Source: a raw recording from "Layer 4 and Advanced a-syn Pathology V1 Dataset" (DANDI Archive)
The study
Alpha-synuclein preformed fibrils, which seed Lewy-like aggregates, were injected into mouse primary visual cortex (V1), and neuronal calcium was imaged there in vivo: in Scnn1a-Cre:GCaMP8s mice at 3-6 months after injection, and in Thy1-jRGECO1a mice at an advanced stage (11-13 months).

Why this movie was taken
It is one of many recordings collected to follow V1 activity over time. It shows live mouse 1807 at 3 months, 300 µm deep, in a visual stimulation run labelled DG (read as drifting gratings). Stimulus times are not stored, and the file does not say whether this mouse received fibrils or was a control. GCaMP8s, targeted mainly to layer 4 excitatory neurons, brightens when they fire; it does not label aggregates. Left: two-photon fluorescence. Right: same field, rise above each pixel's 30th percentile in the clip, 0% (black) to +91% (white); fine speckle is noise, embossed edges are tissue motion. The clip is a 59.6 s excerpt: 150 frames, 0.4 s apart, each averaging 4 raw frames taken at 10 Hz, so faster events are blurred. Frames are rigidly aligned; bleaching is uncorrected. Scale not recorded; orientation may be rotated or mirrored.

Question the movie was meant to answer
Which cells in this V1 field, if any, change in calcium during the run, when, how often, and separately or together?

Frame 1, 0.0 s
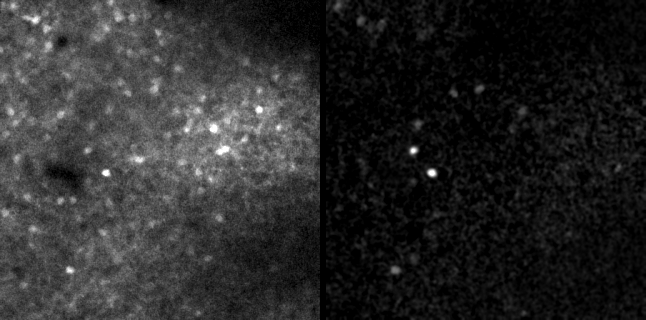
This field holds excitatory neurons of mouse V1, mostly layer 4 cells expressing GCaMP8s, seen as small bright bodies in a haze of labelled dendrites and axons. In V1 generally, layer 4 neurons receive visual input from the thalamus, amplify it through local excitation, and pass it mainly to layer 2/3, while inhibition keeps firing sparse. Each spike opens voltage-gated calcium channels; calcium binds GCaMP8s and brightens the cell, then pumps clear it, so a burst of firing leaves a brief glow. The dark, unlabelled gaps are probably blood vessels.

The run probes which neurons respond, and whether they fire alone or together, in a study asking how alpha-synuclein pathology alters this circuit. Aggregates are not visible here, and this mouse's treatment is unknown.

At the start, activity is sparse. Two neighbouring neurons near the larger dark gap are far above their own baselines, so both probably fired just before or during this frame. A handful of others, including one well away from the pair, are weakly raised. Several bright cells in the densely labelled region show almost no rise, so their brightness probably reflects strong expression or steady resting calcium. One frame cannot show whether the pair shares an input or overlaps by chance.

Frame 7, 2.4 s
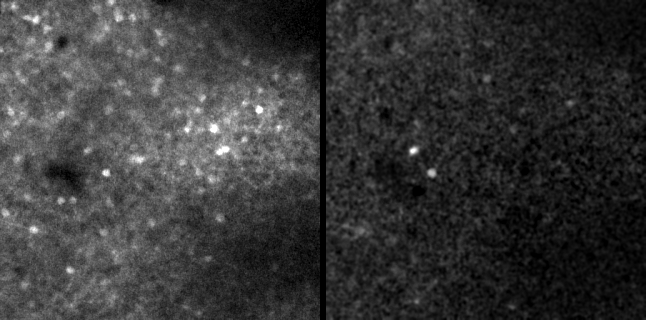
The two active neurons beside the vessel-like gap now part ways, so whatever they may have shared at the start did not keep them in step. GCaMP8s dims in both until about 1.2 s, as expected when firing slows and calcium is pumped out. The cell nearer the densely labelled upper tissue then recovers by 1.6 s and stays raised, probably because it fired again, while its neighbour keeps fading until about 2.0 s. The decay lasts longer than a single-spike GCaMP8s transient usually does, so some firing probably continued. The distant weakly raised neuron also fades without a clear second rise. Without stimulus times, the new rise cannot be tied to a grating.

At 2.4 s a diffuse rise spreads through the haze, strongest away from the densely labelled region. Shared activity in the neuropil, the mesh of labelled axons and dendrites, is the likeliest source, since the tissue brightens broadly while its structure stays in place. The small dark spot beside the pair is the body of a neuron that has not joined the rise. The neighbour's slight upturn stands above the local haze, so it may be new firing.

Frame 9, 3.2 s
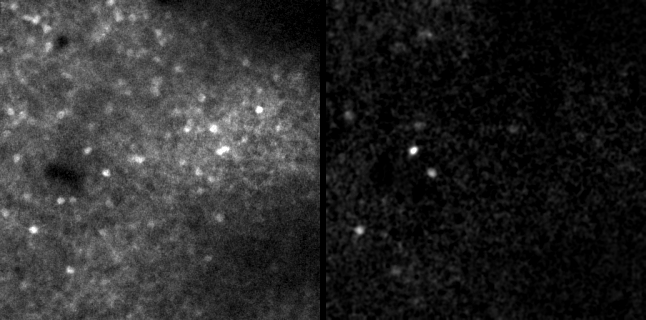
A third neuron joins the pair, so at least three cells now overlap in activity, though not in step. This recruit, across the vessel-like gap from the pair, begins to rise at 2.4 s, is well up by 2.8 s and stays raised at 3.2 s, after the diffuse haze has fallen away. It therefore probably fired rather than being carried up by the surrounding neuropil. The pair cell nearer the densely labelled upper tissue stays high, as repeated firing would keep it. Its neighbour peaks at 2.8 s and partly fades by 3.2 s, which suggests a brief burst followed by calcium clearance, and makes its earlier upturn more likely to have been real.

A few weaker cells also rise around 2.8 s and fade unevenly. A common visual drive or local excitation could explain this clustering in time, but so could chance. The haze peaks in the same sample, which fits a brief rise in shared neuropil activity, and that glow inflates the weaker cells. The dark spot beside the pair is a neuron that stays silent while the tissue around it brightens.

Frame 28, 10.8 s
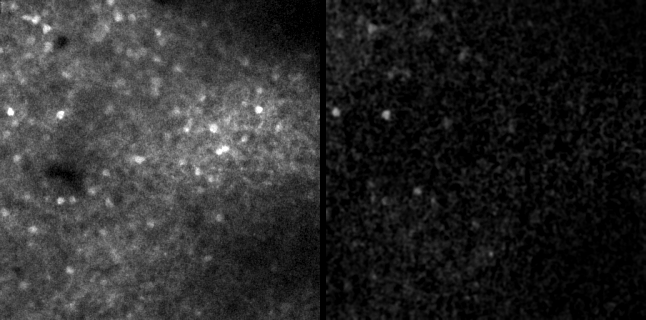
Activity passes from one small set of neurons to another, but the pair first fires again together. The third neuron quiets early, near baseline by 4.4 s apart from a weak return near 6 s. The pair's weaker cell has also nearly faded by 4.8 s, then both members rise at 5.2-5.6 s, which suggests a second, briefer bout that shared input could explain. The stronger cell loses most of its rise by 7.2 s and is near baseline by 8.8 s, as calcium clearance after firing stops would produce, while its neighbour fades sooner.

Two other neurons, on the pair's side away from the densely labelled region, then become active. The outer one flickers at 5.6 s, is raised by 8.4 s and peaks at 8.8 s; the inner one climbs more slowly and is strongest near 10.0 s. Both have partly faded at 10.8 s. Their overlap suggests shared drive, though their onsets differ. A changed grating could recruit cells with different preferences, as mouse V1 mixes these locally, but spontaneous activity would fit too. Weaker rises at 9.6 s coincide with brighter haze and are less secure.

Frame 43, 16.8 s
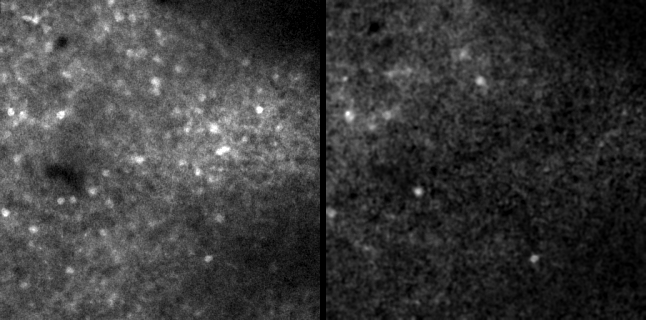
Firing again moves to other neurons, but on different timescales. The outer and inner neurons both dim sharply by 12.0 s and are near baseline by 12.8 s, as expected when firing slows and calcium is cleared. A neuron at the edge of the larger vessel-like gap, weakly raised at 10.8 s, instead climbs to a peak at about 14.0 s, sinks to less than half that rise by 15.6-16.0 s and climbs again by 16.8 s. It never returns to baseline, so it probably kept firing at a changing rate. Another neuron also peaks near 14.0 s but has mostly faded by 15.2 s, so the two overlap without sharing a time course. Brief common input or chance could explain that.

By 16.8 s several neurons rise within about 0.8 s: a distant isolated neuron that was weakly active near 13.6 s, a cell between the outer and inner neurons, one farther toward the densely labelled region and, more weakly, the inner neuron. Each stands above its surroundings, so this is probably a brief bout of shared firing. The haze brightens with them, most strongly in the same part of the tissue, as active neuropil would; a small dark spot there is a cell that stays silent.

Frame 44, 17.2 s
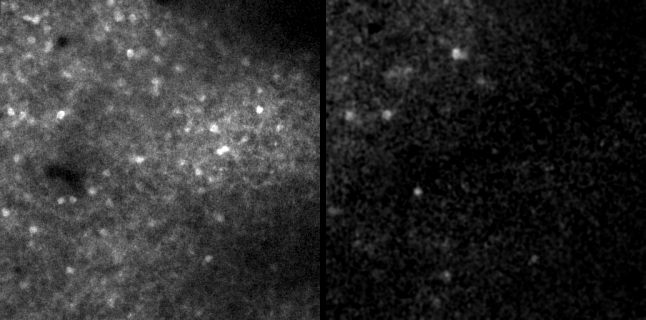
At least two neurons increase their activity while others quiet, so the active set again changes cell by cell. In the tissue away from the densely labelled region, one neuron with a close, weakly raised neighbour brightens sharply. Another, above the larger vessel-like gap, also climbs. Both rise as the haze falls, so new spikes admitting calcium are more likely than a spread of glow from the surrounding neuropil. Their shared timing could reflect common drive or chance within a 0.4 s sample.

The distant isolated neuron loses about half its rise, as does the cell farther toward the densely labelled region, and the cell between the outer and inner neurons also dims. Partial calcium clearance after a brief burst would fit, since the falls persist when the local haze is set aside. The neuron at the edge of the larger gap dims only slightly, supporting the earlier view that its activity is sustained. Without stimulus times, this turnover could be grating-driven or spontaneous.

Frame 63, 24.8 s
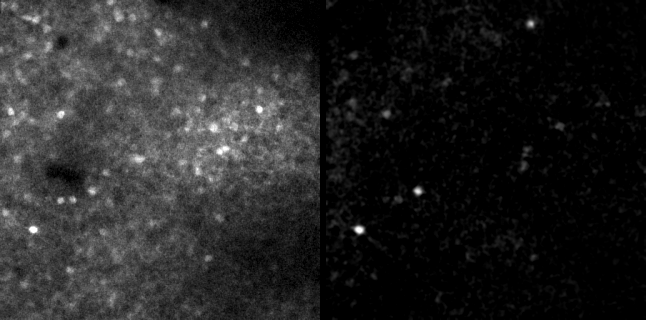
Firing continues in a few neurons, each on its own schedule. The neuron at the edge of the larger gap weakens by 18.8 s, is strong from about 19.6 to 22.4 s, dips at 23.6-24.0 s and rises again by 24.8 s while the haze is low. It therefore probably fired in repeated bursts. The neuron above the gap, the inner one of the earlier two, also fluctuates rather than following one slow course: it dips near 19.2 s, rises by 20.0 s, peaks near 22.8 s, recovers briefly at 24.0 s and is then weaker. Its outer neighbour peaks at 19.6 s and is quiet by 22.4 s, so the two are not locked together.

A cell in the densely labelled region is strongly raised at 20.4-20.8 s. Haze there rises too, but this cell stands well above it, suggesting a brief burst followed by calcium clearance. The neuron that brightened sharply at 17.2 s is already weak by 18.4 s.

The interval ends with the third neuron, across the gap, which was active near 3 s and fires strongly again from 22.8 s, and with a distant one near the dark margin, weakly raised from about 20 s and strong at 24.8 s. Different tuning or spontaneous activity could explain this turnover.

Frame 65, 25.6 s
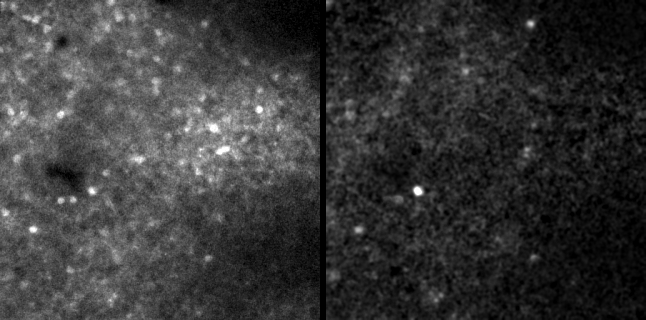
Two strongly active neurons on nearby sides of the larger gap now move in opposite directions, which supports cell-by-cell firing rather than a shared rise and fall. The neuron at the gap's edge stays strong at 25.2 s and climbs further by 25.6 s, so it probably added spikes to the burst already under way, with calcium entering faster than pumps remove it. The third neuron, beyond the gap, drops sharply by 25.2 s and further by 25.6 s. Its fall starts before the haze brightens, so calcium clearance after firing slowed is the likeliest cause.

The distant neuron near the dark margin dips at 25.2 s and recovers by 25.6 s, while the neuron above the gap sinks toward its brightening surroundings by 25.6 s. Haze spreads widely then, as shared neuropil activity would make it, and small dark spots mark neurons that stay silent within it, including one of the opening pair. The faint new rises elsewhere are not secure recruitment, and the glow adds a little to the edge neuron's last increase.

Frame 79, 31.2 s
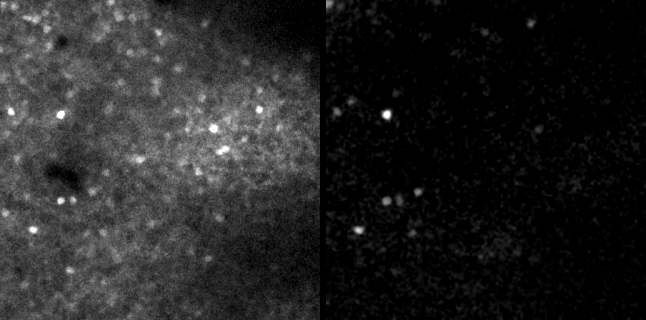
The leading activity passes from the neuron at the larger gap's edge to one on the gap's opposite side, but the two overlap rather than switch. The edge neuron stays strongly raised through 29.6 s, then weakens by 30.4 s despite brighter haze and continues down to 31.2 s, so its firing probably slowed and calcium was cleared. The other, the inner neuron above the gap, climbs from about 28.0 s and is very strong from 28.8 s through 31.2 s. This rise suggests accumulating spikes. Its close neighbour rises only briefly around 28.4 s.

Two adjacent cells beside the edge neuron alternate: one leads at 27.6 and 29.2 s, the other at 30.4-31.2 s, so proximity does not lock their firing. The third neuron, farther out, strengthens from 28.8 s, peaking near 30.0-30.4 s. The distant margin neuron holds a modest rise throughout.

The haze drops sharply at 31.2 s, probably as shared neuropil activity subsides, and some cells dim with it while the inner neuron does not. Overlapping visual drive or spontaneous firing could both explain this handover.

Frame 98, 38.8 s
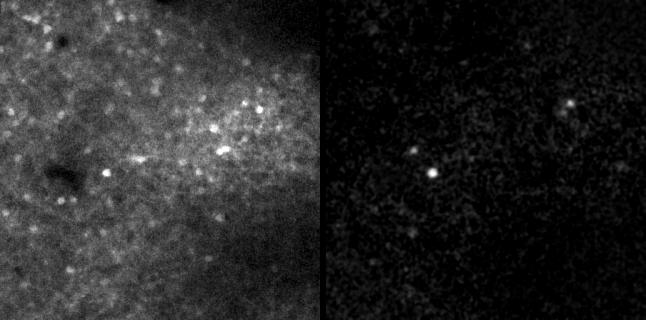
The opening pair fires again as the inner neuron above the larger gap ends its long burst. The inner neuron remains very strong at 33.6 s even though the haze is low, so it probably kept spiking. It weakens by 35.2 s and nears baseline by 36.4 s, as calcium clearance would produce. The edge neuron rebounds briefly near 32.8 s, then it, its adjacent partner and the outer neuron quiet by about 33.6 s.

At 35.6 s three neurons brighten within one 0.4 s sample: both members of the opening pair, silent since about 9 s, and a distant cell beside the smaller vessel-like gap. Their joint onset in low haze suggests shared drive or local excitation, though one coincidence cannot exclude chance. The distant cell fades within about a second, and the pair dims in parallel until 37.2 s. The pair then diverges: one member climbs sharply by 38.8 s while the other stays modest, so the first probably fired again. A neuron in the densely labelled region also becomes active at 38.4-38.8 s; its weak neighbour's rise is less secure. This turnover fits either changing visual drive or spontaneous firing.

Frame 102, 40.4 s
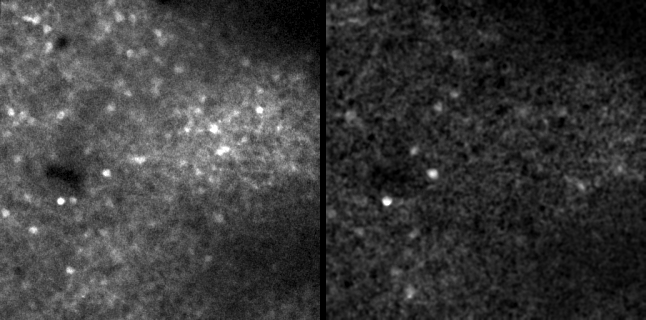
Activity is passing to a neuron on another side of the larger gap, overlapping with the burst already under way. The newly active cell is not the edge neuron, which stays silent, but the farther of the two adjacent cells beside it, last active near 31 s. It is near baseline at 39.2 s, faintly raised at 39.6 s when the haze is lowest, and strong by 40.4 s. That steady climb suggests spikes adding calcium faster than pumps remove it.

The stronger pair neuron, on the gap's densely labelled side, stays high through 39.2 s, then declines modestly, so firing has probably slowed without stopping. Its neighbour remains weakly raised, again not matching its strength. The neuron in the densely labelled region loses most of its rise by 39.2 s even though local haze increases, which favours a brief burst and rapid clearance.

Several weaker cells appear at 40.0-40.4 s with the haze. Two close together, toward the upper margin, stand above their surroundings and probably fired; for the rest, glow from active neuropil could account for the rise. Shared drive and chance overlap both remain possible.

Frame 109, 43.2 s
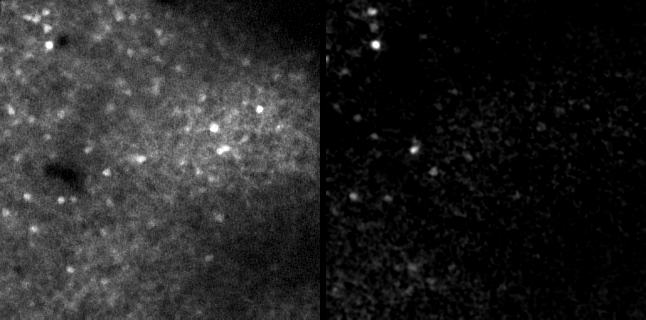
Firing passes to a new set of neurons, while the opening pair, on the larger gap's densely labelled side, swaps roles. The previously stronger member loses most of its rise by 41.2 s and stays weak. The other jumps at 42.0 s and is still strong at 43.2 s. This reversal supports separate spiking histories, although staggered shared input remains possible.

The distant neuron beside the smaller vessel-like gap jumps in that same 42.0 s sample, from little rise to very strong, and remains so. This cell also began with the pair at 35.6 s, so it may share some input with the pair member that now fires; two coincidences are too few to be sure. Because the haze falls while both stay bright, firing explains them better than neuropil glow.

The adjacent cell beside the edge neuron peaks at 41.2 s, loses about half its rise by 41.6 s and lingers weakly, as expected when a burst ends and calcium is cleared.

Two neurons between the gaps and the upper margin rise more briefly, one around 40.8-41.2 s and another at 41.6 s, probably short bursts. Changing visual drive or spontaneous activity would fit this turnover.

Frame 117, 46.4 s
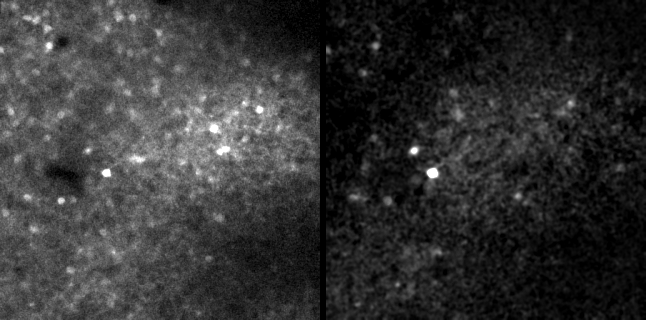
The two neurons on the larger gap's densely labelled side, the opening pair, which had been trading places, now burst together. The one that lost its rise around 41 s is weak at 43.6 s, climbs at 44.4-44.8 s and is the field's strongest by 45.2 s, remaining so at 46.4 s. Its climb begins while the haze is minimal, so renewed spiking is the best explanation. Its neighbour was already raised and strengthens by 44.8 s, then holds. Their overlap allows shared drive, but separate onsets show that neither simply follows the other.

The distant neuron beside the smaller gap fades from 44.0 s, as calcium clearance after its burst would produce, but it levels off at less than half its peak through 46.4 s, so it probably has not stopped firing. A neuron at the near edge of the densely labelled region rises modestly from about 44.4 s, visible even in low haze at 45.2 s. Broad brightening at 46.0-46.4 s makes other late weak rises uncertain.

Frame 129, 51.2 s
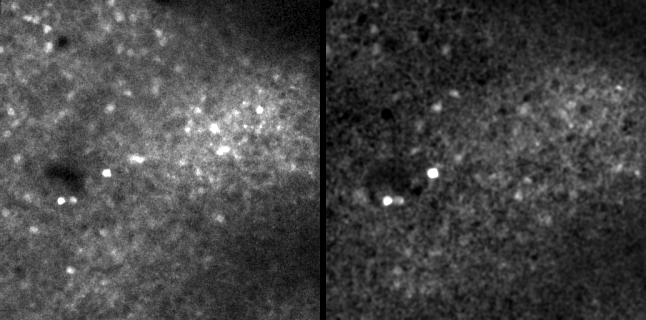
The field enters its busiest stretch while the two neurons that had burst together on the larger gap's densely labelled side separate again. One remains the field's strongest through 51.2 s, still bright in the lower haze at 47.2 s, so it probably keeps firing. Its neighbour weakens by 50.4 s and is only weakly raised at 51.2 s, as calcium clearance would produce.

On another side of the gap, the cell that burst near 41 s climbs steadily from about 48.0 s, suggesting accumulating spikes. Its adjacent cell joins at 51.2 s. The edge neuron beside them stays silent.

Several others overlap. A neuron near the dark margin and two between the gap and the upper margin peak near 49.6-50.0 s, whereas one in the densely labelled region peaks at 48.4-48.8 s and has lost most of its rise by 50.4 s. Another there shows two branches at 48.0 s, one still faintly visible at 50.4 s, probably calcium in its dendrites. Around 48-50 s about 10-14 of some 50 detectable neurons are raised at once, against an average near 4 and more than independently timed bursts should produce. Partly shared drive is therefore likely, but the staggered peaks and durations argue against lockstep firing. Broad haze at 51.2 s, strongest over the densely labelled region, makes late weak rises uncertain.

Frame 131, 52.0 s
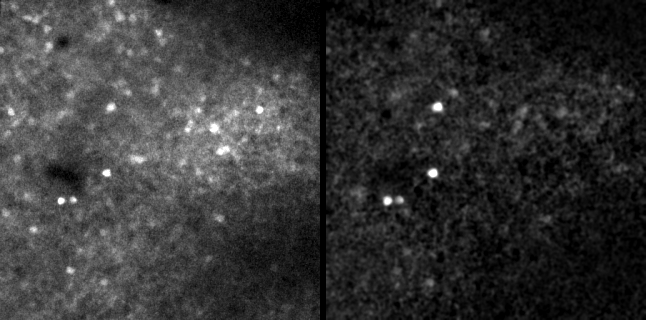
A fourth strong burst joins those under way, in a neuron that had been active moments before. It lies on the densely labelled side of the larger gap, toward the upper margin, where it peaked near 50.0 s and had fallen by about half at 51.2 s. It is strong by 51.6 s and stronger still at 52.0 s, while the haze steadily falls. This fast climb is therefore probably renewed spiking that admits calcium faster than pumps remove it, not a general brightening. A weaker cell close beside it brightens only slightly at 51.6 s, then fades.

The long-bursting neuron nearer the gap stays very strong, so it has probably not stopped firing. Across the gap, the steadily climbing neuron also holds its rise, and its adjacent cell remains raised in the lower haze, making that cell's recruitment more secure. In contrast, most faint rises in the densely labelled region sink with the haze, supporting the earlier doubt about them.

Four cells now overlap, but their different onsets and strengths still fit either partly shared visual drive or chance overlap.

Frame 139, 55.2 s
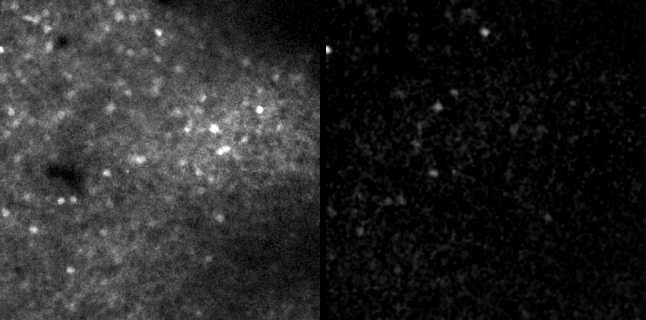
The four overlapping bursts wind down, but unevenly and with a shared flicker on the way. Across the larger gap, the leading neuron drops to its adjacent cell's level by 53.2 s and keeps fading, while that adjacent cell rises again to a peak at 54.0 s; by 55.2 s the first is near baseline and the second weak. The long-bursting neuron and the recent recruit fade more slowly and remain raised at 55.2 s, as calcium clearance after slowing spikes would leave them.

At 54.0 s the long-bursting neuron, the adjacent cell, the recruit's weaker neighbour and the branched signal in the densely labelled region all turn up together. Brief shared drive could explain this, since each stands above its surroundings. The signal's compact lower part could be a cell body, weakening the earlier dendrite reading.

Firing also continues elsewhere: a neuron near the upper margin is raised from 52.4 s, peaks near 52.8 s and only partly fades by 55.2 s, and one at the field's edge, briefly active near 50.5 s, is strong again from 54.4 s and bright at 54.8-55.2 s despite the falling haze. Activity therefore turns over rather than stopping.

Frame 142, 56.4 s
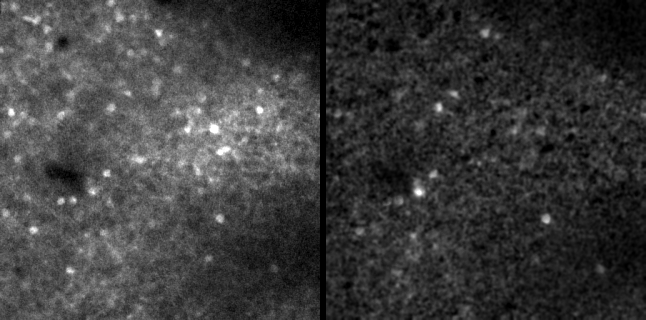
Two separated neurons fire anew as the field-edge cell quiets, so activity again moves between individual cells. The neuron near the dark margin leads: it is weakly raised through 55.6 s, jumps by 56.0 s and then holds, as a short burst followed by slow calcium clearance or continued spiking would produce. The neuron at the larger gap's edge, silent since about 35 s, is faintly raised at 55.6 s, climbs at 56.0 s and is the field's strongest by 56.4 s. Its later, steeper rise suggests accumulating spikes, and its different timing argues against lockstep firing, though shared drive could still contribute.

Haze returns from 56.0 s, probably with neuropil activity, and dark spots within it mark cells that do not rise, but both neurons stand well above it. The fading long-bursting neuron dips and partly recovers, and the recent recruit brightens modestly; neither change is secure evidence of new firing. The field-edge neuron's loss fits calcium clearance.

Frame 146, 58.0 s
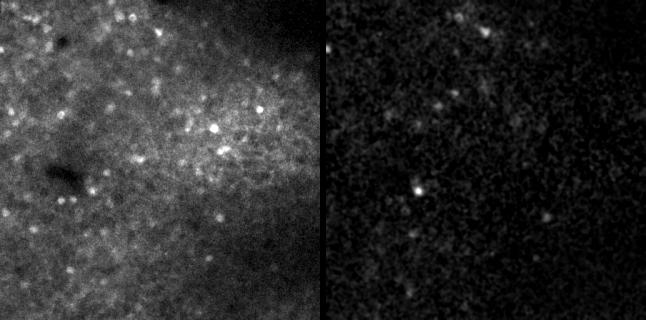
The edge neuron at the larger gap sustains its burst while most others wind down. It peaks near 56.8 s and stays the field's strongest through 58.0 s, even as the haze falls, so it is probably still spiking often enough to offset calcium clearance. A dim signal touching it rises alongside, either its dendrite or a close neighbour.

The neuron near the dark margin instead fades gradually from about 57.2 s, favouring a short burst followed by clearance over continued firing. The long-bursting neuron also dims close to baseline by 58.0 s. Two briefer bouts fall between: the recruit toward the upper margin peaks again near 57.2 s, and the inner neuron above the gap, quiet for most of the last 20 s, is modestly raised at 57.2-57.6 s. Two small cells beside the edge neuron are also modestly raised then and weaker by 58.0 s.

At 58.0 s a neuron near the upper margin brightens again, a close neighbour strengthens, and the field-edge cell that fired near 55 s returns abruptly. Rising against falling haze suggests new spikes. Turnover continues cell by cell, with partial overlap but no field-wide synchrony.

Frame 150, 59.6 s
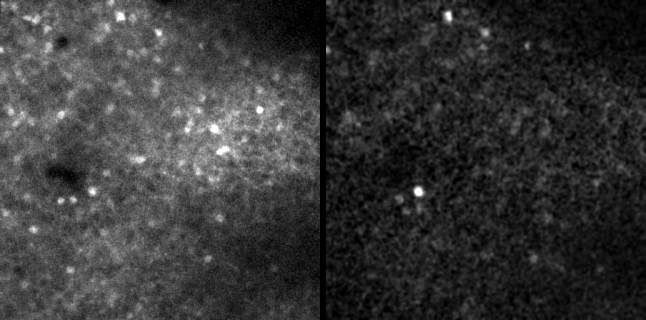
Firing shifts between two adjacent neurons near the upper margin as the edge neuron at the larger gap sustains its burst. One margin cell, modestly raised at 58.0 s, fades by 58.4 s. Its neighbour shows little rise until 59.6 s, then becomes strong within one 0.4 s sample, probably a fresh burst of spikes, since it far exceeds the returning haze. A brighter margin neuron nearby declines slowly, as calcium clearance would produce, while a small cell beside it appears at 59.2 s and is weaker by 59.6 s.

The edge neuron dips slightly, then strengthens at 59.6 s even with the local haze set aside, so it is probably still spiking. The field-edge cell stays bright through 59.2 s before dropping, as a real burst would.

The clip ends as it ran: sparse, overlapping, individually timed bursts, some recurring in the same cells. Grating drive or pathology cannot be judged from this.

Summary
Layer 4 excitatory neurons in V1 generally amplify thalamic input and are kept sparse by inhibition. Firing admits calcium that brightens GCaMP8s, and pumps then clear it. Here, small changing sets of neurons were active throughout. Two neighbours beside the larger vessel-like gap began active, rebounded together near 5.5 s and had faded by about 9 s. Others took over at 8-12 s. The gap's edge neuron then fired in a long fluctuating episode, about 12-31 s, and again at 56-60 s. The inner neuron above the gap was active at about 9-11 s and 17-36 s, strongest at 29-34 s; the third neuron fired near 3 s and again at 23-33 s. The opening pair returned in one sample at 35.6 s, traded strength, burst together around 45-50 s, then separated. A cell beside the edge neuron fired at 40-43 s and 48-54 s. Activity was densest around 48-50 s. Four strong bursts overlapped at 52 s and faded unevenly by 55 s. Fresh activity near the upper margin and in the edge neuron closed the clip. Broad haze changes probably reflect shared neuropil activity: tissue structure stays in place as they come and go, and the dark spots within them are silent neurons. In other work, V1 neuropil fluctuations are coherent over at least 200 µm [PMC5519560].

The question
Partly answered. Many cells clearly change in calcium, usually on individual schedules with loose overlap. The frames at 0.0 and 38.8 s show the same pair active, with relative strengths that differ. Those at 17.2 and 59.6 s show the edge neuron active, among different partners. The edge neuron has two main episodes, the first made of several bursts; the pair has two; about a quarter of some 50 detectable cells have a single bout. On average about 4 are raised at once. Around 48-50 s this reaches 12-14, more than randomly time-shifted traces give, so some coordination is likely, but onsets are staggered and no field-wide synchrony appears. Exact counts, weak responders and sub-0.4 s coordination remain uncertain because of averaging and neuropil glow. Grating responses and any pathology effect cannot be assessed.

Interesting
First, the opening pair returns together after more than 25 s of silence, in the same sample as a distant cell beside the smaller gap, yet its members later diverge. Their traces correlate at about 0.77, above any time shift of 4 s or more (at most 0.51). Partly shared input or similar tuning could explain this, but the pair was picked because it stood out and has only two joint episodes. Correlations across the full 10 Hz recordings, with neuropil removed and stimulus times known, would test it.

Second, some rises last many seconds: one pair neuron stays very strong from about 45 to 54 s. This outlasts a typical single-spike GCaMP8s transient, so repeated firing is likely; slowed calcium clearance is possible. Simultaneous cell-attached recording would separate them, and comparing fibril-injected with control mice would test for hyperexcitability.

Third, several cells in the densely labelled region stay bright with little rise. Strong expression, high resting calcium or steady firing could explain them, and the within-clip baseline hides constant activity. Their steadiness is clear, its cause unknown. Calcium-insensitive excitation or lifetime imaging, then matched phospho-synuclein staining, could distinguish expression, calcium load and pathology.

